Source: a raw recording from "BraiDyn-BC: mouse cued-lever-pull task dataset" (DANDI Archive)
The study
25 water-restricted, head-fixed mice were imaged over 15 sessions while learning to pull a lever with the right forelimb within 1 s of a tone and hold it for a water drop. The collection links cortex-wide activity to movement and learning.

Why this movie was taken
It is one excerpt of many, not chosen for its content, from training day 1 (67 of 230 trials rewarded). Awake male VGluT1-Cre::Ai162 mouse, 176 days old; GCaMP6s in excitatory neurons, wide-field through intact skull, reporting population calcium, not single cells. Olfactory bulbs at top, visual cortex at bottom, left hemisphere on the left. Left panel: blue-excited fluorescence, fixed contrast. Right panel: blue minus violet dF/F against each pixel's 25th percentile in the clip, -4.0% (black) to +23.3% (white); blood-flow signals may remain on vessels. 199 frames, 0-59.4 s, 9 raw frames averaged each (about 0.3 s); scale not recorded. Tones (0.2 s): successful pull at 3.8, 58.0 s; missed at 9.7, 16.2, 21.1, 26.0, 30.9, 38.5, 48.6, 53.3 s. Water: 4.1, 58.2 s. Lever pulls and licks also occur outside rewarded trials. Motion corrected by the authors; no bleaching correction.

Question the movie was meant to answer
How, if at all, does activity across dorsal cortex vary with tones, pulls, licking, water and body movement early in training?

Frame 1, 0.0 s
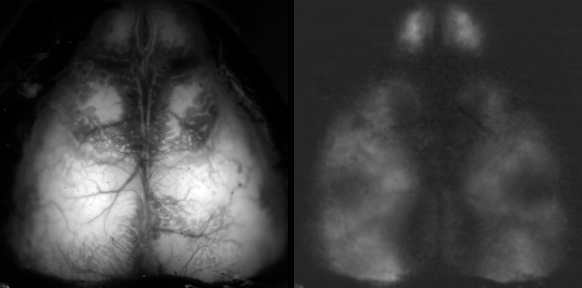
The dorsal cortex and olfactory bulbs of an awake mouse lie here beneath intact skull, with excitatory neurons expressing GCaMP6s. When a population fires, calcium enters its cells and the indicator brightens, so each patch pools many somata and much neuropil, smoothed over hundreds of milliseconds by the sensor. In the raw view, haemoglobin darkens the midline sinus and branching surface vessels. Frontal motor areas normally shape forelimb and licking movements, the somatosensory areas behind and lateral to them receive touch and body feedback, and retrosplenial and visual cortex lie further back. The experiment asks how these areas respond to tones, pulls, licks and water on day 1, when the tone has probably gained little meaning.

No tone has sounded yet, but the brain is not silent. Both olfactory bulbs are the most active regions relative to their own baselines, plausibly from sniffing or odour input. Activity is moderately raised, roughly symmetrically, in medial somatosensory/parietal cortex, lateral cortex and posterior visual cortex, slightly more on the left. Medial frontal and retrosplenial cortex sit near baseline, as does a lateral patch in each hemisphere, perhaps within barrel cortex. This pattern could reflect spontaneous activity or an unseen movement; one frame cannot distinguish them, and residual blood-flow signal may contribute.

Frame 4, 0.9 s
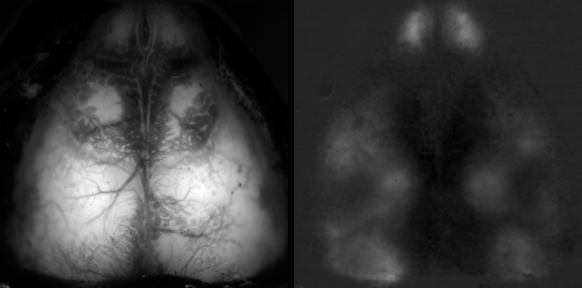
Excitatory activity is falling across the whole dorsal cortex in both hemispheres before any tone, lick or lever pull, so this is an internally driven change or one linked to a movement the sensors do not register. Frontal, retrosplenial, somatosensory and visual cortex all lose about the same amount, roughly 3% dF/F in 0.9 s, which points to a shared excitatory drive waning rather than to one area switching off. Medial frontal and retrosplenial cortex started near their baselines and so drop below them, while anterolateral frontal cortex fades to its own.

Sensory regions stay higher only because they started higher. Paired medial somatosensory/parietal patches, perhaps hindlimb or trunk cortex, now stand out as compact islands, with weaker activity left in lateral somatosensory and posterior visual cortex, mostly on the left. Their neurons probably still receive thalamic or local recurrent drive. A fall matched between hemispheres fits common arousal or thalamic input. GCaMP6s decays slowly, so firing may have dropped earlier and faster than the signal. Residual blood-volume change could add to so general a fall.

The olfactory bulbs stay nearly constant, so their elevated signal is not following this cortical swing.

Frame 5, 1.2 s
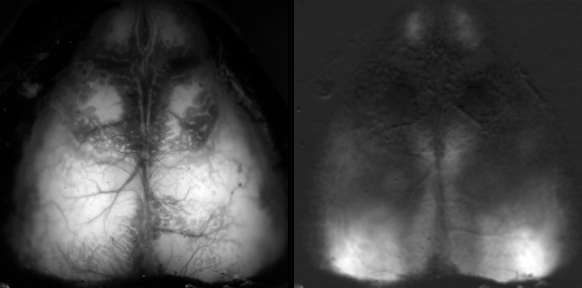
Excitatory populations in both visual cortices have switched on abruptly, within about 0.3 s, ending the decline. Calcium rises steeply across posterior cortex in both hemispheres, peaking in posterolateral visual areas. Retrosplenial cortex and a strip of medial cortex farther forward climb from below baseline to moderately above it. The paired somatosensory/parietal islands sink into their surroundings and anterolateral frontal cortex stays near baseline, so this is a regional shift rather than global excitation.

Such a fast, bilateral rise suggests shared visual or arousal-related drive, with retrosplenial cortex perhaps recruited through its connections with visual cortex. No tone has sounded, so a light change, eye movement or spontaneous event are all possible. Relief-like vessel and skull edges appear at the same time, hinting at slight brain displacement and thus body movement, but displacement alone would not produce these broad, matched patches.

The olfactory bulbs dim markedly, so their earlier steadiness did not last.

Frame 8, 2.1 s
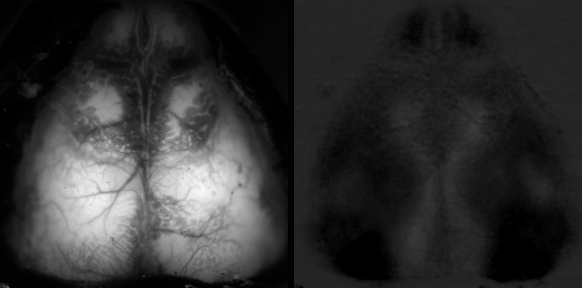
Excitatory drive to visual cortex has collapsed as quickly as it arrived. Both posterolateral visual areas fall from more than 20% dF/F to baseline within about 0.6 s, then well below it by 2.1 s. Without a tone yet, this looks like a brief burst rather than sustained visual drive. The fall outpaces GCaMP6s clearance alone (half-decay about 0.4-0.65 s in cortex of Thy1-GCaMP6s mice; PMC4177405), so firing probably stopped at once and something else pulled the signal down too. Local inhibition, which this indicator does not report, or loss of thalamic input could have ended the firing. Activity-triggered blood inflow, if incompletely corrected, could speed the fall and exaggerate the undershoot, and slight brain displacement may have inflated the peak.

Retrosplenial and adjoining medial visual cortex decay more slowly and stay near or slightly above baseline, so they do not simply follow lateral visual cortex. Weak paired activity appears in medial frontal cortex as lateral sensory cortex quietens, perhaps the start of a forward shift. The olfactory bulbs also sink below baseline. The relief-like edges fade, suggesting that any brain displacement has settled.

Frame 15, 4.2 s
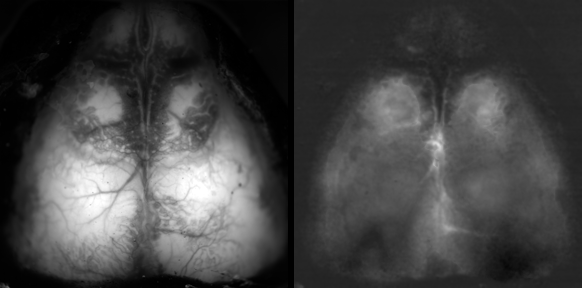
Excitatory neurons in anterolateral frontal cortex of both hemispheres switch on around the first successful trial. Just before the tone at 3.8 s, most cortex is quiet: the earlier medial frontal activation peaked near 2.7 s and faded, along with a brief, mostly right-sided visual patch, so the suggested forward shift was only transient. Paired frontal patches rise first at 3.9 s, while somatosensory cortex remains low. By 4.2 s they are the strongest broad cortical sites, and activity has spread through medial, somatosensory and lateral cortex; posterior visual cortex stays low.

This frontal-first order fits motor drive for the lever pull and licking, which the sensors both register from 4.1 s, probably joined by limb and mouth feedback and arousal. Frontal cortex clearly leads somatosensory cortex, but its lead over the movement is not resolved at 0.3 s. The patches are bilateral although one forelimb pulls, so they do not isolate a forelimb command and may owe much to licking. With tone, pull, licking and water (4.1 s) packed into 0.3 s, their contributions cannot be separated. The sharply brightened midline sinus and branch vessel probably reflect movement or incomplete blood correction, not neuronal firing. The olfactory bulbs recover towards baseline.

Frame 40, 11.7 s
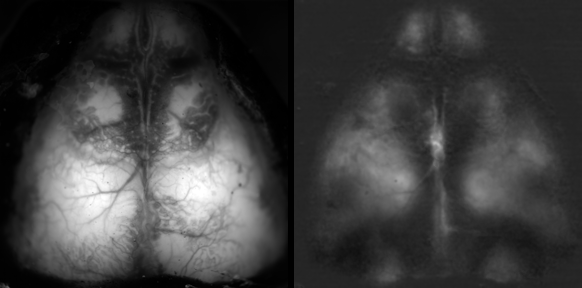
The cortex runs through the same two-stage response twice, once around the rewarded pull and again after the missed tone at 9.7 s. Frontal excitation peaks at 4.5 s, then gives way to somatosensory cortex by 5.4 s. The paired medial islands peak near 6.9 s at about 15% dF/F, after licking and pulling have ended at 6.3 s but while body movement is at twice its session average. They have largely faded by 9.3 s, when a strong right visual patch precedes the tone. Visual and frontal cortex rise together at 9.9 s, frontal cortex peaks at 10.2 s, and by 11.7 s the medial and lateral somatosensory areas dominate while retrosplenial cortex is low.

Because no water followed the second tone, reward is not needed for this sequence. The mouse did lick the dry spout from 10.2 s without pulling the lever, so licking and body movement are the likely drivers, with limb, trunk and mouth feedback sustaining the somatosensory phase; the tone probably prompted the licking. The midline vessel signal returns with each licking bout.

The olfactory bulbs climb from 4.2 s, peak near 7.5 s just after the islands, drop below baseline, then partly recover with the second sequence, perhaps through sniffing coupled to movement.

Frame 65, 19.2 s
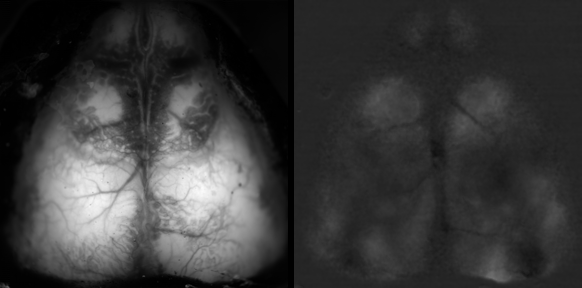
The cortex runs a third cycle around the missed 16.2 s tone, but this time frontal excitation clearly starts before the sound. The somatosensory phase persists to about 13.2 s, after licking and a lever contact end at 12.3 s, then collapses by 14.1 s, leaving visual cortex active, most strongly on the right. By 15.6 s frontal, midline retrosplenial and visual populations are active together while somatosensory cortex is low. Body movement is then only a fifth of its session average, so this is probably a quiet-state pattern. It partly resembles the default-mode coactivation of retrosplenial and cingulate cortex described in rodents (PMC9931216), though visual cortex takes part here.

Frontal cortex does not change at the tone itself. Excitation becomes nearly cortex-wide by 16.8 s as the mouse licks (16.5-17.0 s) and moves, again with the midline vessel signal. By 18.0 s it has retreated to the somatosensory islands and a right visual patch, and by 19.2 s mainly weak frontal patches and a visual remnant are left. The broad phase fits licking and body movement, perhaps prompted by the tone, with body feedback outlasting the licks.

The olfactory bulbs fall well below baseline at 15.6 s and surge at 18.0 s, again after the somatosensory phase, as sniffing coupled to movement or arousal would predict.

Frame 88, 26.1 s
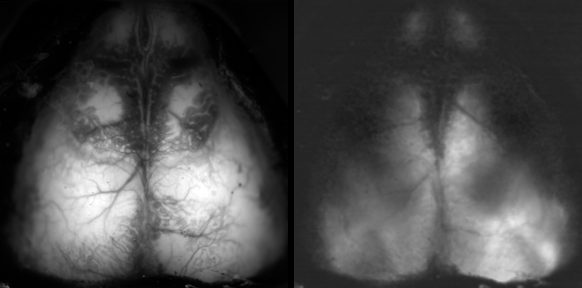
Anterolateral frontal cortex fires in two bilateral bursts before the missed 21.1 s tone, each followed by somatosensory cortex, and a medial-visual network then takes over. The first burst, at 19.5 s, accompanies a short lick bout (19.6-19.8 s); by 20.4 s frontal cortex is below baseline and the somatosensory islands remain. The second is far larger: between 20.4 and 20.7 s frontal cortex leaps from below baseline to beyond the display ceiling, before the sound, with no lick or pull recorded. Excitation spreads to lateral somatosensory cortex and the islands by 21.3-21.6 s as frontal cortex fades. Frontal-first order therefore holds, and the tone arrived during the burst rather than causing it. An unrecorded mouth or body movement, or motor planning, may have driven it.

This activity collapses by 22.8 s and lateral frontal cortex undershoots. Retrosplenial and visual cortex flash at 23.1 s, frontal and retrosplenial populations rise together at 24.6 s, and by 26.1 s medial frontal, retrosplenial and especially right visual cortex dominate. The mouse is nearly still from 22 to 26 s, so this is probably a quiet-state pattern; its growth begins before the 26.0 s tone. Its right bias could reflect unequal visual input.

The bulbs peak at 21.9 s, just after the islands, and fade to near baseline by 24.9 s.

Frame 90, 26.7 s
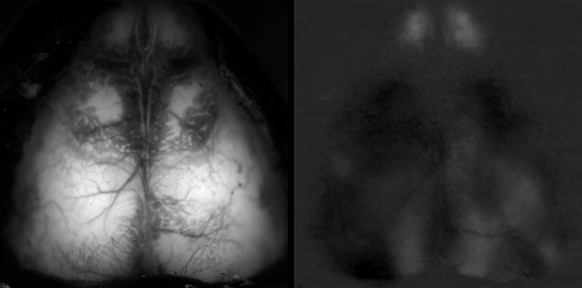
The medial-visual network shuts down just after the 26.0 s tone, and no sensorimotor wave replaces it within 0.7 s. Medial frontal, retrosplenial and right visual populations lose most of their signal between 26.1 and 26.4 s, then fade more slowly. By 26.7 s, left posterior visual cortex and anterolateral frontal cortex lie below baseline, while medial visual strips and right lateral cortex stay weakly raised.

The tone may have interrupted a quiet-state pattern, but visual cortex collapsed just as fast before any tone, so the timing could be chance. No lick or pull is registered here, and the missing broad response weakens the idea that the sound itself reliably drives one; without a movement, sensorimotor cortex stays quiet. The drop, to about a quarter in retrosplenial and less in visual cortex within 0.3 s, is faster than GCaMP6s clearance allows, so even an abrupt end of firing needs help from residual blood-flow signal.

The olfactory bulbs brighten modestly while somatosensory cortex stays weak, so their link to somatosensory phases is not obligatory.

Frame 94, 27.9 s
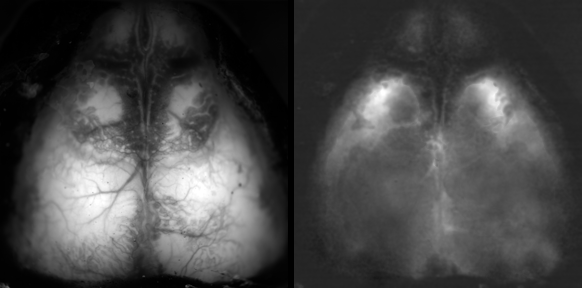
Excitatory neurons in anterolateral frontal cortex of both hemispheres ignite together about 1.6 s after the 26.0 s tone, ending a near-global lull. Activity first sinks below baseline across most cortex by 27.0-27.3 s, with only right posterolateral visual cortex beginning to recover. Within the next 0.3 s the frontal patches switch on, with weaker activity in retrosplenial and medial cortex, while the somatosensory islands stay low. By 27.9 s somatosensory cortex has begun to fill in, still diffusely, and excitation extends back along lateral cortex as the frontal patches strengthen to about 19% dF/F.

Frontal-first order therefore returns, without reward and too late for a simple sensory response to the tone. The mouse licks from 27.8 s, without pulling the lever, so the burst probably drives a late or self-initiated lick bout; frontal cortex starts within about 0.2 s of the first contact. Mouth and body feedback, or arousal, could then recruit somatosensory cortex. The last note's missing sensorimotor wave now looks delayed rather than absent. The midline vessel signal reappears with the licking, probably from movement or residual blood signal.

The olfactory bulbs fade as cortex activates, so the two do not simply share one drive.

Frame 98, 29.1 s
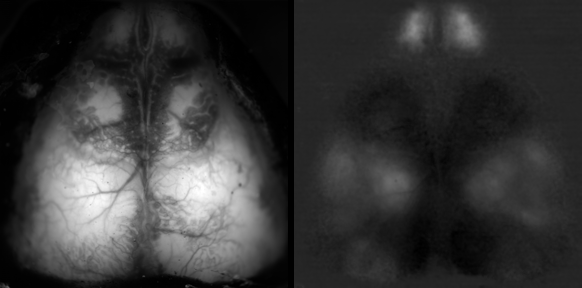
Excitation leaves anterolateral frontal cortex and settles in somatosensory cortex, completing the frontal-first sequence in about 1 s. Frontal patches dim sharply at 28.2 s, just as the paired medial islands emerge. The islands stand out by 28.5-28.8 s, while frontal, retrosplenial and medial visual populations fall to or below baseline by 29.1 s.

This handover fits a brief motor command for licking followed by mouth, limb and trunk feedback, with body movement at its session average from 28 to 30 s, though a cortical wave or arousal could produce the same order. The left island outlasts the right, but no lever pull is recorded, so feedback from a right-forelimb pull does not explain it; an uneven body movement or unequal local activity could. The frontal undershoot probably combines ended firing with delayed blood inflow. The midline vessel signal peaks at 28.2 s, as the licks end, and is gone by 28.8 s, consistent with a short movement.

The olfactory bulbs climb throughout, again peaking late in the somatosensory phase, so any coupling to movement or sniffing probably lags the frontal burst.

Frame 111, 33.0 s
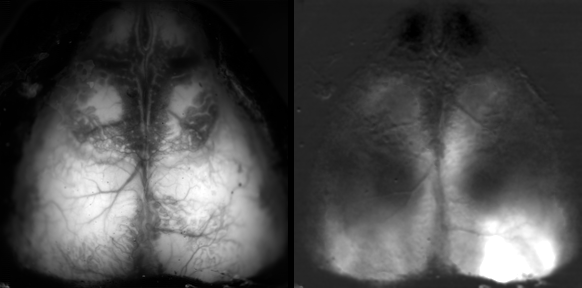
Excitatory populations in visual cortex erupt about 2 s after the missed 30.9 s tone, after the sensorimotor activity has collapsed. Nearly all dorsal cortex sinks below baseline by 29.7 s. Anterolateral frontal cortex rises weakly at 30.3 s, before the tone, and a still weaker somatosensory and retrosplenial phase follows at 30.6 s, a miniature of the earlier handover. Both have faded by 31.2 s, so the sound evokes no clear broad response, and no lick or pull is recorded.

Medial frontal and retrosplenial cortex rise at 31.8 s and partly subside. Paired lateral visual patches then appear at 32.4 s and expand by 33.0 s, when right visual cortex exceeds the display ceiling, the medial strip is active again and frontal cortex is weakly raised. Somatosensory cortex stays low. The right bias suggests stronger left-eye input or uneven local excitability, though a spontaneous or arousal-driven burst is possible. Relief-like edges return, as in the 1.2 s burst, with a slight shift of the brain that hints at body movement; such displacement cannot explain so large a regional signal.

The olfactory bulbs fade throughout to well below baseline, again low when the medial-visual network is strong.

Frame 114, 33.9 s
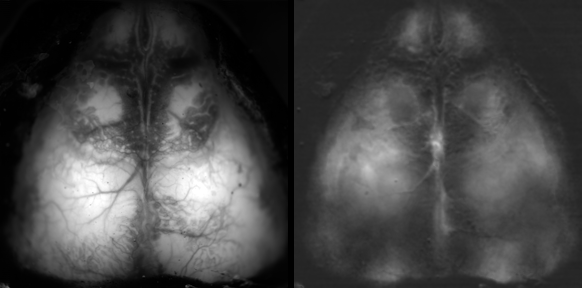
Excitation switches from the medial-visual network to a lateral sensorimotor one within 0.9 s as the mouse starts to lick (33.2-34.1 s), with no tone in this interval. Right visual cortex falls sharply at 33.3 s and has lost most of its signal by 33.6 s, leaving only weak posterior visual remnants on both sides by 33.9 s. Such a drop is faster than GCaMP6s clearance alone, so firing probably ended abruptly, with brain movement or residual blood signal adding to it.

Medial cortex stays raised at 33.3 s, then dims as somatosensory and lateral populations fill in diffusely. By 33.9 s these dominate, more strongly on the left. Anterolateral frontal cortex, already weakly raised while somatosensory cortex was at baseline, strengthens only to about 8% dF/F, so licking does not need a strong frontal burst. The sharp midline vessel signal appears with the first licks at 33.3 s, and mouth and body feedback or arousal probably recruit somatosensory cortex. No pull is recorded during these frames, so the left bias does not reflect a completed right-forelimb pull, though an unregistered limb movement could contribute.

The olfactory bulbs rebound to baseline by 33.3 s and above it by 33.6 s, rising with somatosensory cortex, so the lag I suggested earlier is not consistent.

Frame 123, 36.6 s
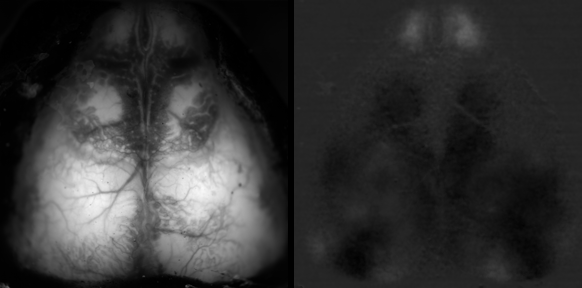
The sensorimotor network holds its excitation for about 1.5 s without a tone, recruits posterior cortex, then shuts down. Licking stops at 34.1 s, the lever is touched at 34.5 s, and body movement runs well above its session average, so prolonged body movement with touch feedback probably sustains the phase. Somatosensory populations peak at 35.1 s: the left medial island stays the stronger, while lateral somatosensory cortex becomes stronger on the right, which does not fit a purely right-forelimb signal. Lateral and posterior visual areas join by 34.8 s as anterolateral frontal cortex wanes, perhaps through arousal; the midline vessel signal has gone by 34.5 s.

The olfactory bulbs surge to about 20% dF/F at 35.4 s, just after the somatosensory peak, perhaps through sniffing. They are strong while visual cortex is active, so the bulbs are not simply opposed to visual activity.

Somatosensory cortex then collapses between 35.4 and 36.0 s, with a right lateral somatosensory patch and both posterior visual cortices lasting longest; relief-like edges at 35.7 s suggest another movement. By 36.6 s most cortex lies at or below baseline, deepest in posterolateral areas, probably from reduced firing plus residual blood-flow signal, while the bulbs remain modestly active.

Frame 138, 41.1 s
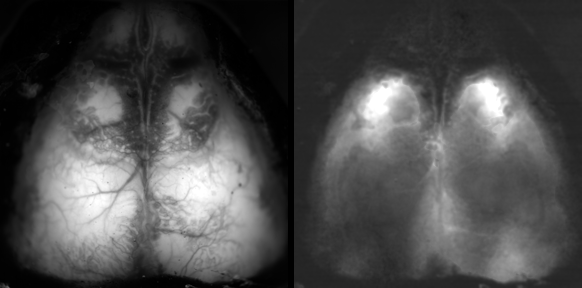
Excitatory neurons in anterolateral frontal cortex of both hemispheres fire strongly about 2.6 s after the missed 38.5 s tone, as the mouse makes a late lever pull (41.0-41.2 s) with a single lick. A weaker sensorimotor cycle came first. Visual cortex sinks deepest at 37.2 s, then frontal and somatosensory populations are broadly active by 38.1 s after a short lick bout (37.7-38.0 s), before the tone. Visual cortex rises briefly on both sides at 38.7 s, just after the tone, but by 39.6 s everything has largely collapsed, so the sound added no obvious broad wave.

A short frontal burst at 39.9 s, with no lick or pull recorded, leaves weak frontal and posterior visual pairs at 40.2 s while somatosensory cortex is well below baseline. By 41.1 s the frontal patches exceed the display ceiling, with retrosplenial, medial visual and lateral cortex also raised. In other mice, stimulating a similar frontal region opens the jaw and silencing it impairs licking (PMC6859494), so the burst may carry mouth as well as forelimb commands; arousal could contribute. Midline vessel signal accompanies both lick-linked activations, consistent with movement or residual blood signal.

The olfactory bulbs again peak late in the somatosensory phase, at 38.7 s, and are near baseline during the frontal burst.

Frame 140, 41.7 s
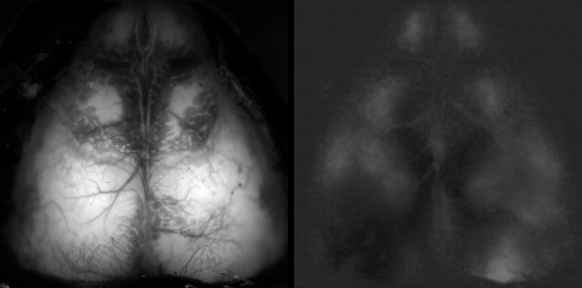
Anterolateral frontal excitation collapses within 0.6 s as the pull ends, and the handover to somatosensory cortex begins but stays weak. The frontal patches fall from beyond the display ceiling to about 13% dF/F at 41.4 s, as paired medial and left lateral somatosensory populations rise slightly. By 41.7 s these too are fading, only a little above baseline, while medial frontal cortex, the medial flanks and left posterior visual cortex lie slightly below theirs.

The order repeats the 28-29 s sequence, but a stronger frontal burst has so far brought less somatosensory activity, so frontal strength does not set the size of that phase. The forelimb did pull and the tongue touched the spout once, yet body movement over these 2 s was less than half its session average. The somatosensory phase may therefore depend on movement of the whole body more than on the pull itself. The last part of the drop is too steep for GCaMP6s clearance alone; with midline vessel signal fading too, movement or blood-flow residue probably inflated the peak.

Right visual cortex outlasts the rest, suggesting partly separate drive. The olfactory bulbs rise as cortex falls, again lagging a frontal burst.

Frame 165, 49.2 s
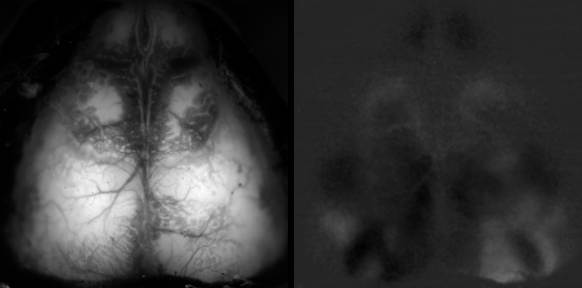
Excitatory populations run two strong frontal-first episodes with no tone between 41.7 and 48.6 s, each at an unrewarded lever pull without licking, so sound and reward are not needed. At 42.6 s, just after a pull at 42.5 s, anterolateral frontal cortex reaches about 13% dF/F, and by 42.9 s somatosensory and lateral cortex are broadly active. Right visual cortex flashes at 43.8 s, then both visual cortices sink well below baseline.

With the pull at 44.7-44.8 s, frontal cortex leaps beyond the display ceiling. Excitation passes to the paired somatosensory islands from 45.0 s; they peak at 45.9 s, when frontal cortex is at baseline. This is a clear motor-to-body-feedback handover. A weaker frontal and somatosensory pulse at 46.8 s has no recorded lick or pull, but midline vessel signal suggests movement.

Somatosensory cortex drops below baseline by 48.0 s. In the 0.3 s starting with the missed 48.6 s tone, frontal cortex rises briefly to about 9% and right visual cortex more lastingly, with no lick, pull or broad wave; a small sound response or chance timing could explain this. By 49.2 s visual cortex is a mosaic of raised and suppressed patches, perhaps retinotopic zones. The olfactory bulbs peak at 46.2 s, just after the islands, then fall below baseline.

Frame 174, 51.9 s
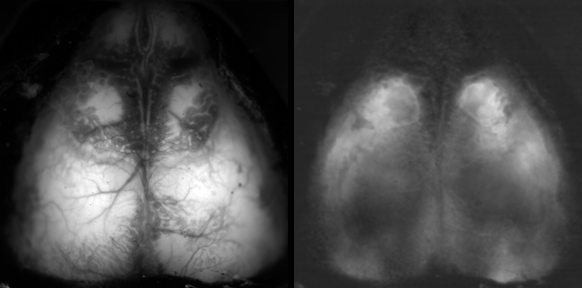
Excitatory neurons in anterolateral frontal cortex fire in two bilateral bursts starting about 1.8 s apart, at 49.8 and 51.6 s, while the mouse is almost still. At 49.8 s the frontal patches are accompanied by retrosplenial and left posterior visual activity. They fade by 50.1-50.4 s, leaving a weak somatosensory phase that lingers to 51.0 s. The second burst is stronger: by 51.9 s excitation also runs back along lateral somatosensory cortex, more on the right, with retrosplenial and posterior visual cortex raised, while posterior parietal/barrel territory lags.

No tone closely precedes either burst. No lick or lever contact is recorded, and body movement is only 0.1-0.2 of its session average, so licking, late pulls and large body movements are poor explanations. The bursts could be spontaneous, reflect motor planning without action, or accompany small face, whisker or jaw movements that never reach the sensors; lateral recruitment would suit the last. The midline sinus stays only weakly raised, unlike during licking, so residual vessel signal is less likely to explain the bursts. The weak islands fit a still body.

The olfactory bulbs lie below baseline at 49.8 and 51.6 s, again low during frontal bursts.

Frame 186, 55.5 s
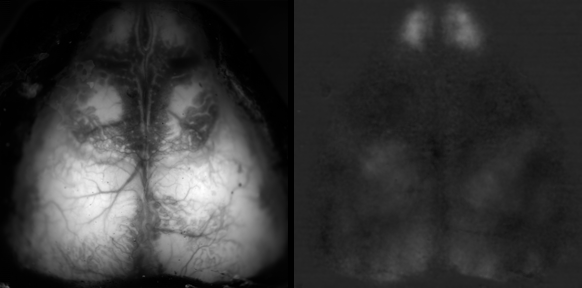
Excitatory populations across most of dorsal cortex become active together just after the missed 53.3 s tone, as the mouse licks the spout (53.5-53.8 s). The second frontal burst had been fading since 51.9 s, with a small rebound at 52.5 s, and left frontal cortex weakly active while medial somatosensory/parietal cortex lay at or below baseline at 53.1 s. The first broad rise comes at 53.4 s, after the sound, in visual, retrosplenial and somatosensory cortex, and frontal cortex reaches its own small peak at 53.7 s. A tone-prompted lick bout, with arousal, is therefore plausible here, although other tones brought neither licking nor a wave. The midline vessel signal flares at 53.7 s, consistent with movement or blood-flow residue.

No frontal lead is seen at this onset. The somatosensory islands and posterior visual cortex strengthen by 54.3 s and persist at 54.9 s as frontal cortex drops below baseline, probably through feedback from body movement, which continues after the licks, and arousal-enhanced visual activity. Both largely collapse by 55.5 s.

The olfactory bulbs surge by 54.3 s, peak at about 54.9-55.2 s and outlast the cortex, again fitting delayed sniffing rather than shared cortical drive.

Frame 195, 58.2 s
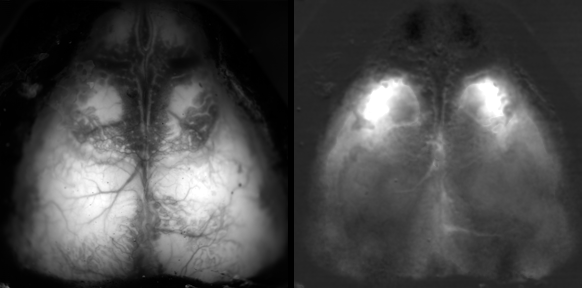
Excitatory neurons in anterolateral frontal cortex fire bilaterally, beyond the display ceiling, around the second successful trial, from a network already primed before its tone. Most cortex sinks far below baseline by 56.4 s, probably through reduced firing plus residual blood signal, leaving weak frontal and posterolateral visual pairs. Frontal and retrosplenial populations are raised together by 57.0 s while somatosensory cortex stays low and the mouse is nearly still, again the quiet-state pattern. Lateral visual cortex dips at 57.3 s and partly recovers as the frontal patches strengthen slightly.

The large burst starts in the 0.3 s from 57.9 s, which contains the 58.0 s tone, and peaks at 58.2 s with excitation also along lateral cortex. Pull, licking and water are all registered from 58.2 s, so frontal cortex leads the recorded movement by up to about 0.3 s, as a motor command should. With almost no body movement beforehand, a movement long under way is unlikely; a fast response to the tone, or a pull already being prepared, fits better, but one trial cannot separate them. Similar unrewarded bursts argue against reward as the cause. Midline vessel signal returns with the licking.

The olfactory bulbs fall below baseline by 57.0 s and remain low.

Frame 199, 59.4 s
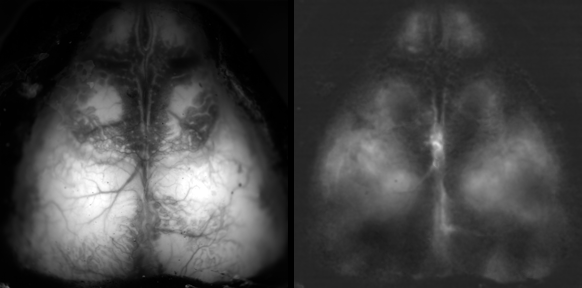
Excitation passes from anterolateral frontal cortex to somatosensory cortex after the second water delivery, repeating the handover seen after unrewarded bursts. The frontal patches remain strong at 58.5 s, fall fastest from then to 59.1 s, and are only weakly raised by 59.4 s. Somatosensory populations are already rising at 58.5 s, so the phases overlap. By 59.1 s the paired medial islands and lateral somatosensory cortex dominate. This fits a motor command followed by limb, trunk and mouth feedback: the mouse holds the lever and licks throughout these frames. Frontal activity thus marks the start of the movement more than its continuation.

Posterior visual cortex stays near baseline, lowest on the left, so body-related excitation is not cortex-wide. The midline vessel signal strengthens and persists with the licking, consistent with movement or residual blood signal. The olfactory bulbs recover from below baseline to clearly active, again lagging the frontal burst, perhaps through sniffing.

Across this excerpt, activity follows the mouse's own actions more closely than tones or reward. Most large frontal bursts accompany recorded licks or pulls, though those at 20.7-21.0, 24.6 and 51.6-51.9 s do not, while the somatosensory islands track body movement.

